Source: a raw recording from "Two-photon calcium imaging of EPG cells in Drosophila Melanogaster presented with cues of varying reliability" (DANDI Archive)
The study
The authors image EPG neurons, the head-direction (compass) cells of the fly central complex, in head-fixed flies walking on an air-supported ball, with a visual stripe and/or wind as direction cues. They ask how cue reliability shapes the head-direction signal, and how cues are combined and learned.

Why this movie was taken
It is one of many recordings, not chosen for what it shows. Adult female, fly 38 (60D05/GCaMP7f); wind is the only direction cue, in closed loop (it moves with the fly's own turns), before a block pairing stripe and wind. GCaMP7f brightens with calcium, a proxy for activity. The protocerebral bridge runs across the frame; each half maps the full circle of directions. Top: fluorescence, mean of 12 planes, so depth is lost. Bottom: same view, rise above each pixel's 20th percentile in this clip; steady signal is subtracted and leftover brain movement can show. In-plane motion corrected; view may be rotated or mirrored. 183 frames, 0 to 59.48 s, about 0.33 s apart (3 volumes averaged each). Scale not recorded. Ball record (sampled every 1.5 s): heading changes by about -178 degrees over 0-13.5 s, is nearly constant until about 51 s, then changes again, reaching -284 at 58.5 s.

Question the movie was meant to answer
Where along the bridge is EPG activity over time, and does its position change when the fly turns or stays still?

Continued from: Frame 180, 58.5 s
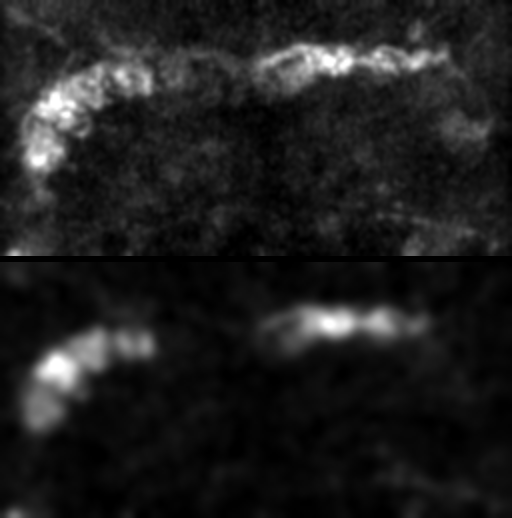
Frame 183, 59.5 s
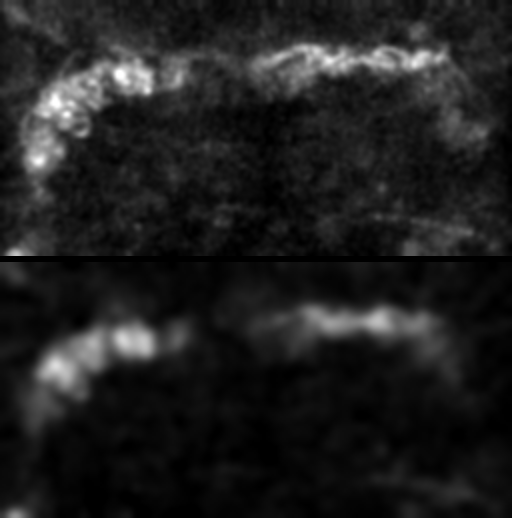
The EPG bump carries its forward step through, and the leading side now takes over as the trailing side empties. In one half, the outermost axons fade to a remnant and the second glomerulus dims after 58.8 s. The fourth brightens to match it by 59.5 s, and a fifth emerges faintly. In the other half, the peak nearer the midline declines until the next outward patch leads, and activity spreads toward the lateral end. This handover, missing in the widening near 12 s, confirms travel.

The third glomerulus stays dimmer than both neighbours, perhaps because newly driven EPGs overlap with slowly clearing GCaMP, or because labelling is uneven.

The bump's centre is now about 80 to 90 degrees, or two glomeruli, from where it reappeared, against about 100 degrees of net turning on the ball by 58.5 s. The bump has thus followed this turning period closely, stepping back with the counter-turn, holding when the turn slackened and moving forward with each forward swing, probably with a short lag. Turning and wind cannot be separated, because the wind moves with the fly.

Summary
EPG neurons carry the fly's heading as one bump of activity, copied into each half of the protocerebral bridge. From other work, recurrent loops and broad inhibition sustain it, PEN neurons shift it with turning (PMC5440168), and ring neurons relay cues; those tuned to wind contact EPG neurons (PMC9477501).

At 0 s the bump straddled the wrap point, active at both lateral ends and the midline. It slid forward until about 10 s, with matched handoffs in both halves, by roughly 90 to 120 degrees while the ball turned about 130. It nearly held when turning slackened at 6 to 9 s. A backward step began at 10.8 s. The brain then moved in depth, and at 12.1 to 12.4 s activity spread over much of the bridge before shrinking toward the wrap point by 14 s, after turning had stopped.

Calcium faded by about 20 s and stayed near baseline until 51.3 s, apart from faint paired flickers at about 27 to 28, 35.5, 39 and 47.4 s. The bump reappeared by 52.0 s, before heading had changed by more than a few degrees. It stepped back onto the wrap point at 53.9 s, forward by 54.9 s, held for about 2 s, and travelled forward again from 58.2 to 59.5 s.

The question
The movie answers much of it. EPG activity mostly occupied one lateral end and its inward neighbours, with a matching patch from the midline outward in the other half. The bump moved when the fly turned. In the second turning period, the ball swung back 51 degrees, forward 92, paused, then forward 72, and the bump stepped in the same order and direction; its net shift of 80 to 90 degrees compares with about 100 on the ball. These sizes depend on how uneven labelling is corrected, and five ball samples cover this period. Tracking was loose in the first turn: the bump ran ahead at first, stepped back from 10.8 s against the net turn, and lost its shape around 12 s.

When the fly was still, the bump faded rather than staying bright and fixed. During the pause, faint fluctuations in one half went with those at the matching ring position in the other (mean correlation about 0.25, against 0.1 or less by chance), even after tissue signals were removed, so a very weak bump probably persisted. Its centre appeared to wander by up to one or two glomeruli, so exact holding is not shown. The same fly's bridge also went quiet when it stopped with a stripe as the cue, so the silence is not specific to wind. Wind and self-motion cannot be separated here.

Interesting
After about 30 s of near silence the bump returned where the faint flickers had been, close to where activity was centred at about 14 s and about one glomerulus behind its last clear position at 10.8 s. A weakly active ring may hold heading at rest, or steady wind may re-ignite it there. The return is clear; its cause is not. Removing or rotating the wind during a pause would separate the two, ideally with baseline taken from other periods.

EPG activity spread over several glomeruli at 12.1 to 12.4 s as turning ended. Inhibition may loosen briefly, but the brain moved in depth at the same time, so confidence is low. Faster imaging with a calcium-independent marker, plus recording or silencing inhibitory Delta7 neurons, would test it.

The bump followed the second turning period closely but ended the first near its starting position after 178 degrees of turning. The loss came with the reversal, spread and fading around the stop, not during most of the turn. A brief unsampled counter-turn, a wind correction or the depth shift could each explain it. Aligning the full-rate ball and wind records with bump position would test this.

